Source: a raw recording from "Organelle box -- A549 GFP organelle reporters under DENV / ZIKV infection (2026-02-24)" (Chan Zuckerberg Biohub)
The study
Live A549 human lung adenocarcinoma cells, each well carrying one GFP-tagged organelle marker, were imaged in 3D every 6 h on a spinning-disk confocal under four conditions: two uninfected replicate wells, dengue virus and Zika virus. The collection allows organelles to be compared with and without infection.

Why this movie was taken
It is one of 17 uninfected control fields (wells A3 and B3) with this marker; nobody chose it for what it shows. Left, grey: GFP-tagged VPS35, a marker for retromer/endosomes, as the archive's maximum projection, which may not span the full cell depth. Right, grey: label-free phase reconstructed from brightfield, one plane of the same field. Only 4 frames, at 0, 6, 12 and 18 h after the first; in infected wells filming began a few hours after virus was added. Scale 0.352 µm per pixel. Fluorescence is reduced in size, with gamma 0.7 and fixed contrast; the brightest parts can saturate. There is no correction for bleaching, drift or focus. Cells can move, divide or detach unseen between frames. The predicted nucleus and membrane channels are not shown.

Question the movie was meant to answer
Without virus, how do the VPS35 signal and the cells look over 18 h, as a baseline for the infected wells?

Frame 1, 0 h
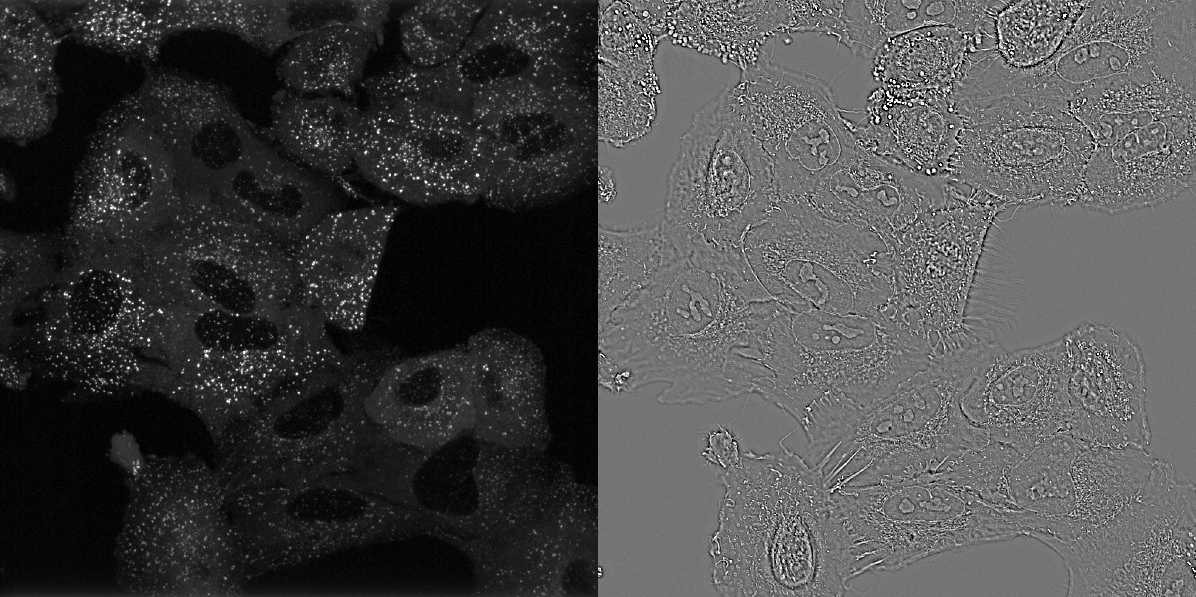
These A549 cells are sorting membrane proteins through their endosomes, and GFP-VPS35 marks where. VPS35 is the core of retromer, which it forms with VPS26 and VPS29. From other work, Rab7a and SNX3 recruit retromer onto endosomes, where it sends receptors and transporters back to the Golgi or plasma membrane (PMC6031384), sparing them from lysosomal degradation. Flaviviruses fuse from within endosomes (PMC3206597) and replicate on remodelled ER, so the infected wells ask whether this network changes; these cells show how it behaves without virus.

At the start, retromer is divided between many separate puncta, probably endosomes or small clusters of them, and a fainter cytosolic pool. Most nuclei exclude the diffuse pool, and the dots over them probably lie above or below, flattened in by the projection. In several cells the brightest puncta crowd beside the nucleus, as expected if microtubule motors draw endosomes inward, while others scatter toward the edges. The brightest puncta differ about fivefold between neighbours, perhaps through tag expression, endosome load or cell thickness.

Most cells are flat, joined in islands with open substrate between them, with clear nucleoli in phase; a few near the top are thicker, with beaded margins. One cell bordering a gap has drawn in its edge and left a fringe of retraction fibres. It is thick, its centre is coarsely clumped in phase, and no clear nucleus excludes VPS35. Cells entering mitosis pull in their margins and leave such fibres (PMC9106588), so it may be about to divide; an ordinary retreat of the edge would leave similar fibres.

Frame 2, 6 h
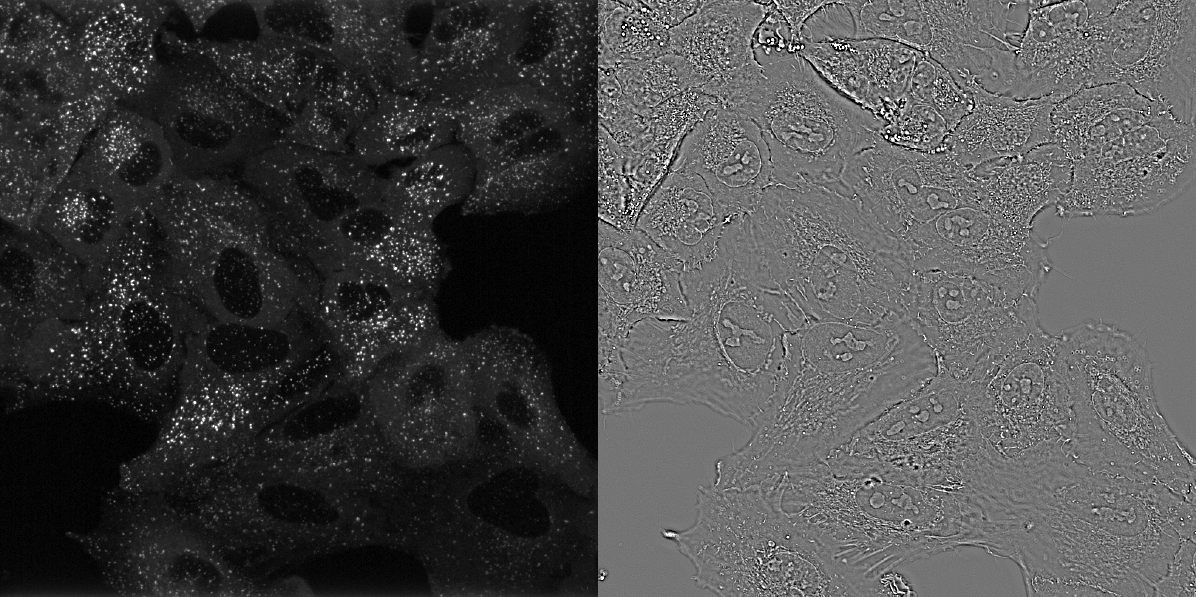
The A549 cells have rearranged and closed part of the open substrate, while retromer keeps its split between endosomal puncta and cytosol. Cells now nearly fill the upper-left gap, and empty substrate falls from roughly 16% to 10% of the field. Migration and spreading probably did most of this, with division or entry from outside the field adding cells.

The margin that trailed fibres has also moved out over bare ground. Where that one thick cell sat, two flat neighbours now hold matching swarms of bright puncta beside clear, moderate-sized nuclei. They may be its daughters, which fits its earlier look of a cell rounding up for mitosis, although a neighbour could have moved in.

Two more neighbours, near the filled gap, each hold a compact cluster of VPS35 puncta beside a nucleus of about 165 µm², roughly half the size of the larger nuclei below them. They may be daughters of the one cell there that had a cluster at 0 h. Recycling endosomes in other cells gather at the centrosome around division (PMC3310825), and retromer endosomes may do the same, but six hours unseen leaves both parentages a guess.

Neighbours still differ in punctum brightness, and puncta per covered area are almost unchanged, with no field-wide clumping or loss. Uninfected cells thus move and change neighbours considerably within 6 h, so a shifted cluster alone would not indicate infection.

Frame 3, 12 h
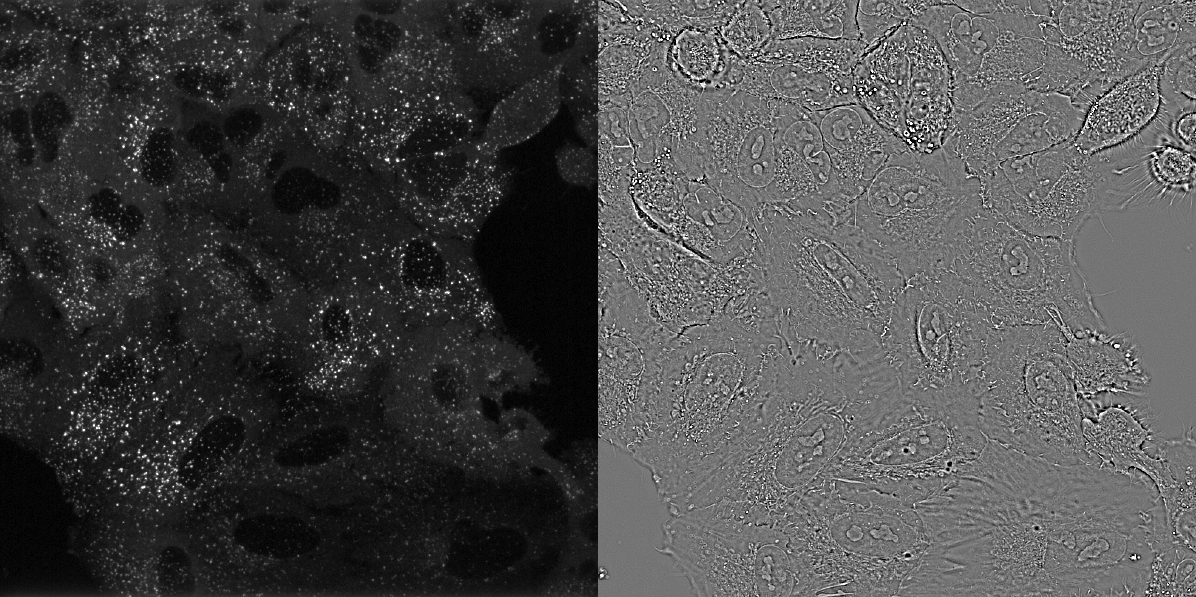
The uninfected monolayer keeps remodelling, with retromer still split between puncta and cytosol. Cells cover most of the lower-left gap, close the small bottom one and take part of the right-hand one, leaving about 6% of the field empty. Of two cells with bright puncta near the lower-left gap, one holds about four fifths of them on the side of its nucleus facing open substrate, and the other only slightly more than half. Migrating cells often place centrosome and endosomes ahead of the nucleus, which may explain the first cell.

At the lower right, one margin cell has given way to two small, thick bodies facing each other across a narrow cleft. Their outer edges are beaded and spiked, and each holds a tuft of puncta beside a small dark patch, perhaps a nucleus. They are probably daughters still respreading after division, although two cells retracting could look alike; the margin between them has barely moved.

At the upper right, a spindle-shaped cell and a rounded one anchored by fibres carry many small, dim puncta spread evenly, with no cluster and no clear nucleus against a bright diffuse pool. Both may be entering division or losing adhesion; thickness could raise the diffuse signal. The spindle-shaped cell has puncta about as numerous per area as its neighbours but less than half as strong, so baseline includes cells with weak, dispersed puncta.

Near the suspected daughters of 6 h, compact clusters still sit beside nuclei, one of them lobed, but the cells have moved and their parentage stays unproven. In the upper middle, a small nucleus-like body with its own nucleolus lies apart from the main nucleus, probably a micronucleus left by faulty chromosome segregation.

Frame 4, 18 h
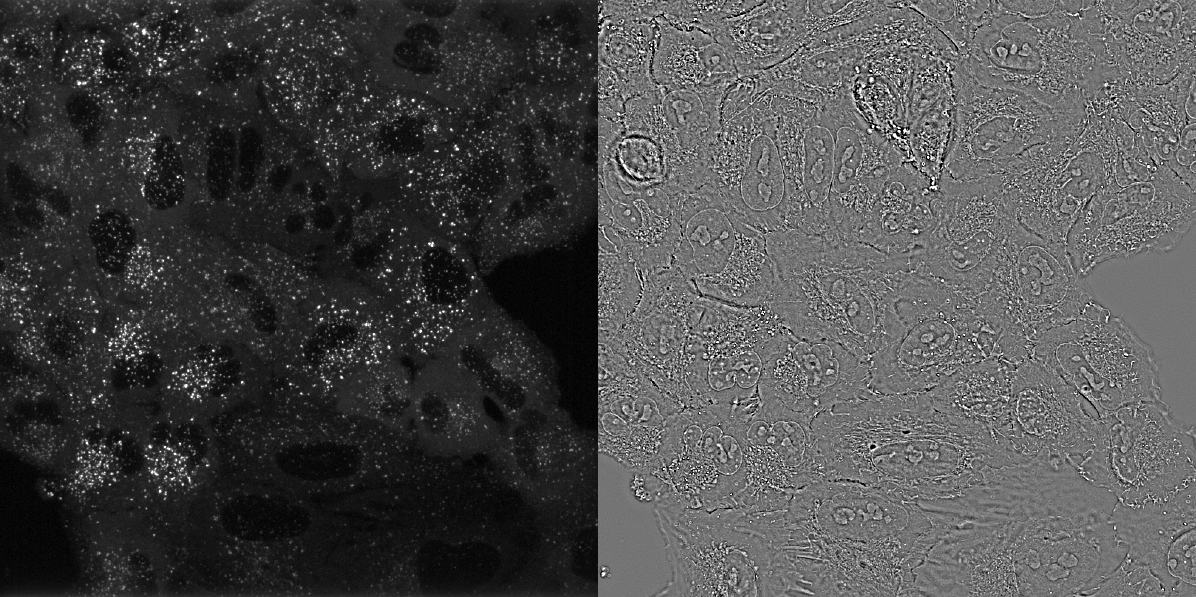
The uninfected cells have probably divided, and their endosomes have regathered. Near the lower-left gap, the two broad cells with bright VPS35 puncta at 12 h are gone, replaced by four smaller cells in two pairs. Each has a round cluster of puncta set against a lobed or indented nucleus of about 160–195 µm², half the size of nuclei in the flat cells nearby. About a third of the punctate signal around each cluster centre lies within 7 µm of it, against about a fifth at 12 h, so the endosomes are drawn in more tightly. Two divisions would explain the doubling, the matching brightness and the small nuclei, with endosomes gathering around the centrosome in each daughter; migration remains possible. The clusters lie on differing sides of their nuclei, so facing open substrate is not a general rule.

At the lower right, the two thick bodies have become two flat cells with nuclei of nearly equal size, and their margin has advanced. This favours division over retreat, although a small hole persists beside them. At the upper right, flat cells with puncta and clear nucleoli replace the spindle-shaped and rounded cells, which respread, divided or left unseen.

One cell in the upper middle shows several small VPS35-free compartments. In phase most have an outline like a nuclear envelope and some hold nucleolus-like bodies, so this is more likely a nucleus split into several parts than a set of vacuoles.

Over 18 h, the punctate–cytosolic split persists and only about 4% of the field stays empty. Compact perinuclear retromer and an occasional abnormal nucleus occur without virus.

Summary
Retromer sorts membrane proteins out of endosomes, sending them to the Golgi or plasma membrane before lysosomes can degrade them. Throughout these 18 h, GFP-VPS35 marks many separate puncta, probably endosomes, above a dimmer cytosolic pool excluded from most nuclei. Individual puncta cannot be followed across six-hour gaps, so the movie shows where retromer is, not its cargo traffic.

The cells change more than this split does. At 0 h they form islands, with about 16% of the field empty. By 6 h they nearly fill the upper-left gap, and two bright cells occupy the margin where one thick cell had trailed fibres. At 12 h they cover most of the lower-left gap; at the lower right two small spiky bodies replace one cell, and two upper-right cells are spindle-shaped or rounded, with weak, dispersed puncta. By 18 h those lower-right bodies have become flat cells and about 4% of the field is empty. Near the lower left, two broad cells have given way to four smaller ones with compact clusters beside their nuclei, probably through division.

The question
The movie answers it largely for this field. VPS35 stays punctate plus cytosolic, and detected puncta per covered area vary by only about 4% between frames, with no field-wide clumping or loss. Average VPS35 brightness over the cells stays within about 8%. Neighbours differ severalfold in brightness. The cells become more crowded as gaps close at every step. Clusters form and loosen, and some cells have weak, dispersed puncta, so none of these features alone would indicate infection.

Two other control fields, one from this well and one from the second, also close their gaps; puncta density stays nearly steady in the first and falls by about 8% in the second. One dengue and one Zika field overlap them in this coarse measure, so a difference would need many fields, matched for cell density, and measures of single cells. Bleaching and focus were not corrected, so small brightness trends should not be read.

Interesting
1. Compact clusters appear in two probable daughter pairs at 18 h, and similar ones sit beside small nuclei at 6 h. Endosome position may follow the cell cycle, with tight gathering soon after division and later spreading. Confidence is moderate for division, low for the cycle link. Imaging every 10 minutes with a centrosome and a cell-cycle marker would test it.

2. One upper-middle cell at 18 h has several small VPS35-free compartments, most outlined like nuclei and some with nucleolus-like bodies. A small satellite nucleus lay nearby at 12 h. A multi-part nucleus after faulty mitosis is the likeliest reading; early death is less so. In HeLa cells under replication stress, micronuclei form after mitosis from lagging chromatids or bridges and persist (PMC2851613). A DNA stain, a lamin stain and a caspase reporter would test it. Because it occurs without virus, infected wells need counts, not examples.

3. Broad, flat cells near the bottom keep faint puncta, under half as many per area as bright cells, and show prominent fibres in phase. Cells with matching large nuclei appear there in every frame with no sign of division, while brighter cells nearby seem to divide. They may express less tag, carry fewer endosomes or simply be thinner; slower cycling is a guess. Confidence is low. Total VPS35 antibody staining, volume measurement and lineage tracking would test it.

